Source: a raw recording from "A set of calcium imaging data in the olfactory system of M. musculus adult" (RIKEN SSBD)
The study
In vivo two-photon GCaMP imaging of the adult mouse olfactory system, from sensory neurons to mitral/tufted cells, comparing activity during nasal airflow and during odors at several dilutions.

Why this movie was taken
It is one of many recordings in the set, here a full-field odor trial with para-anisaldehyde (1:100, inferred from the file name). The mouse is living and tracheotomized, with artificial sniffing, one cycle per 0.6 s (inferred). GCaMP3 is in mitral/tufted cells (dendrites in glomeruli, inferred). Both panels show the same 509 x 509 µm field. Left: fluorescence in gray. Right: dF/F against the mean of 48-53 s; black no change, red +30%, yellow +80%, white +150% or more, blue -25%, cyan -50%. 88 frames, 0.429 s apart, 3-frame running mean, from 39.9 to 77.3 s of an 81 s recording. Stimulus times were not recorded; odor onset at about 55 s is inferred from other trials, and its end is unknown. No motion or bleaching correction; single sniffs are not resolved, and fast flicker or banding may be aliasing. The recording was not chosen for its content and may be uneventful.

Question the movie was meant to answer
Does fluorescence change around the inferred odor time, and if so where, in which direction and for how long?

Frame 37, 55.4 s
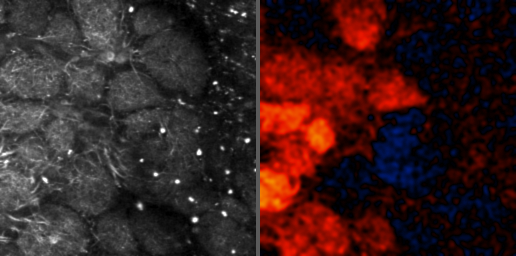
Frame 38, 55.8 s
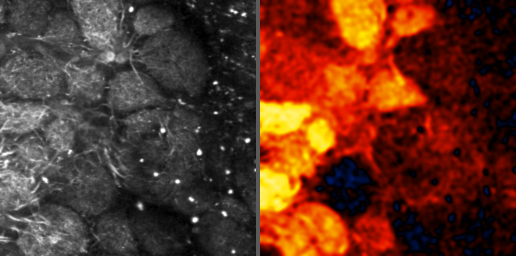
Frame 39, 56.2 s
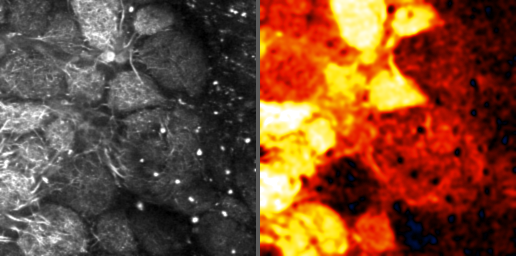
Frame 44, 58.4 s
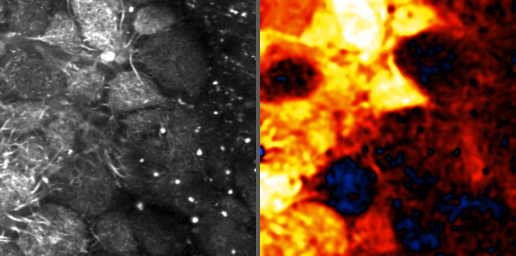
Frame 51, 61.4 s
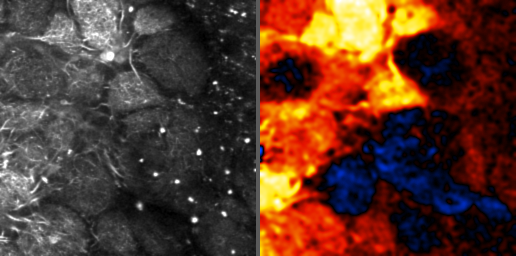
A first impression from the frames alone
Early, fast-adapting responder returns late and holds for several seconds. Frames: this glomerulus is among the strongest at onset, loses calcium much faster than other strong responders, and is close to baseline at 68.3 s. It then climbs from 68.7 s, lags the wedge's second rise, plateaus, steps up again by about 73.4-73.9 s and is only starting to fall at 77.3 s. Knowledge: GCaMP3 decay alone cannot maintain such a late rise. Inference: the delay relative to the wedge suggests a clock specific to each glomerulus. One idea is that a high-affinity receptor channel is blocked or desensitized by concentrated odor and recovers only once residual odor is low. Slow disinhibition or a persistent tufted-cell state would also fit.

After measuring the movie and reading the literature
One glomerulus responds again after odor ends
In three of three recordings of the same patch of a mouse's olfactory bulb, one glomerulus lights up at odor onset, fades to about a third, nearly goes dark when the odor seems to end, and about one to two seconds later lights up again for most of the remaining seven or so seconds of the movie.

What could not be tested comes first. No receptor-axon, blank or other-dilution movie was offered, and there are no odor or airflow traces. The cause is therefore open; the response itself is not.

In three of three movies of one field, a small glomerulus on the left edge does something that none of the other 16 regions I measured does in full. When para-anisaldehyde arrives at about 55 s it is among the strongest responders, but it falls to about a third of its peak, while two other strong glomeruli keep nearly two thirds. When strong responders switch off at about 67.6 s, which I take as odor offset, it drops almost to baseline by 68.3 s. It then rises again, reaches half height 1.4 to 1.9 s after offset, and stays high to about the end of the file at 77.3 s, above its own late-odor level.

Drawing the region each time only from the other two movies, after registration, gives late means of 1.03, 0.92 and 0.73 with the trough at 68.3 s each time. The movies' noise is uncorrelated, so they are separate recordings. The 3-frame mean blurs timing by about a frame but cannot make a rise lasting about 8 s, and indicator decay near 0.5 s cannot make a rise at all. The further step near 73.5 s lies within noise and does not repeat.

The lag behind the wedge-shaped glomerulus is real. The reason for it is not known. The glomerulus above dips below baseline at the target's trough and then rises weakly, which suits inhibition followed by release. Against that, the target never falls below baseline, and the lower-right region, at or below baseline at that time, does not rebound. Desensitized receptors meeting residual odor would also fit. Against that, the strongest sustained responders do not respond again, and the dip needs slow receptor recovery. Three other regions that adapt about as much stay near baseline afterward, so adaptation alone does not predict the return. The blocked-receptor idea remains untested.

The source paper could not be read; its Figure S4 may plot these traces. The nearest paper opened, PMC13066794, already reports many-second OFF responses of mitral/tufted glomeruli in mice, with nearly exclusive ON and OFF sets. What is left as new is one glomerulus, in one field and with one odor, that is strong in both, with a trough and a delay between. That is a clean new case of a known kind. The decisive test is receptor-axon imaging in this glomerulus across concentrations and durations, with odor and airflow measured.

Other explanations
1. Motion, focus, splicing or display scaling: under 2%. Survives registration and offset changes; other regions are flat.
2. Running mean, blur or excerpting: cannot produce it. A 3-frame mean smears a step over about 2 frames, so it blurs timing by about 0.4 s and makes the trough shallower; it cannot create a rise lasting about 8 s. The excerpt ends at 77.3 s, so the duration is a lower bound.
3. Slow indicator decay: excluded.
4. Spontaneous event: under 2%; same time in 3 of 3, none in the target in the 15 s before odor.
5. Out-of-focus light from the glomerulus above: about 3%; its late signal is 0.13-0.27 against 0.75-1.04. Leakage the other way could explain part of the neighbor's rise.
6. A different cell group from the ON response: possible, 15%. ON and late pixel patterns correlate at 0.69-0.81, below late-late (0.88-0.96) but similar to baseline brightness (0.57-0.78), so undecided.
7. Airflow or valve change at odor end: 10%; no trace exists.
8. Inhibition specifically from the wedge: weak; correlation -0.80, -0.26, 0.02.

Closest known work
Nearest: PMC13066794 (passages opened), 'Conserved post-odor dynamics in the olfactory systems of mice and locusts'. Same: mitral/tufted glomerular OFF responses in mice that last many seconds, tentatively explained by release of odor-evoked inhibition. Differs: ON and OFF sets there are nearly exclusive and anticorrelated. Left as new: one glomerulus strong in both, with a trough between and a 1.4-1.9 s delay. Pixel correlation of ON and late maps is -0.03 to 0.01 outside the target, but this is one field, one odor and a different measure, so it does not contradict their population result.
PMC3578271 (passages opened): juxtaglomerular cells with OFF responses whose timing follows odor duration. Differs: single interneurons, transient, in cells other than the ON cells.
PMC6397952 (passages opened): mitral/tufted cells that respond to concentration decrements. Differs: sniff-scale spiking.
PMC11908152 (passages opened): mitral/tufted glomeruli whose responses rise then fall with concentration, through inhibition. Differs: dose curves, not time courses.
PMC8474650 (passages opened; no hit for offset terms): heterogeneous mitral/tufted response types not seen in receptor input.
PMC3610170 (passages opened): apparent offset responses from sniff bursts; less applicable if sniffing is artificial.
Patterson, Lagier and Carleton 2013 on odor afterimages: recalled, not opened.

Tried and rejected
Extra step at 73.4-73.9 s: within noise, no repeat. Fast adaptation as predictor of the late rise: rejected; other regions with plateau/peak at or below about 0.4 in all three movies (the one below, the small middle one, the central one) have late means of only 0.02-0.11. 'All late risers were ON responders' (my first version): withdrawn, because the round region, suppressed during odor, also rises 0.09-0.19. 'The field shuts off together' (first version): narrowed, because the wedge rises again and the right edge brightens briefly then (0.22-0.29), and the offset marker is one strong responder. Fixed reciprocal relation with the wedge: inconsistent. Late map as inversion of the ON map: correlation about zero outside the target, in this field. Distinct sub-glomerular origin: not resolvable. Decline over files (1.03, 0.92, 0.73): file order as trial order is inferred, n = 3. No search remained for receptor rebound.

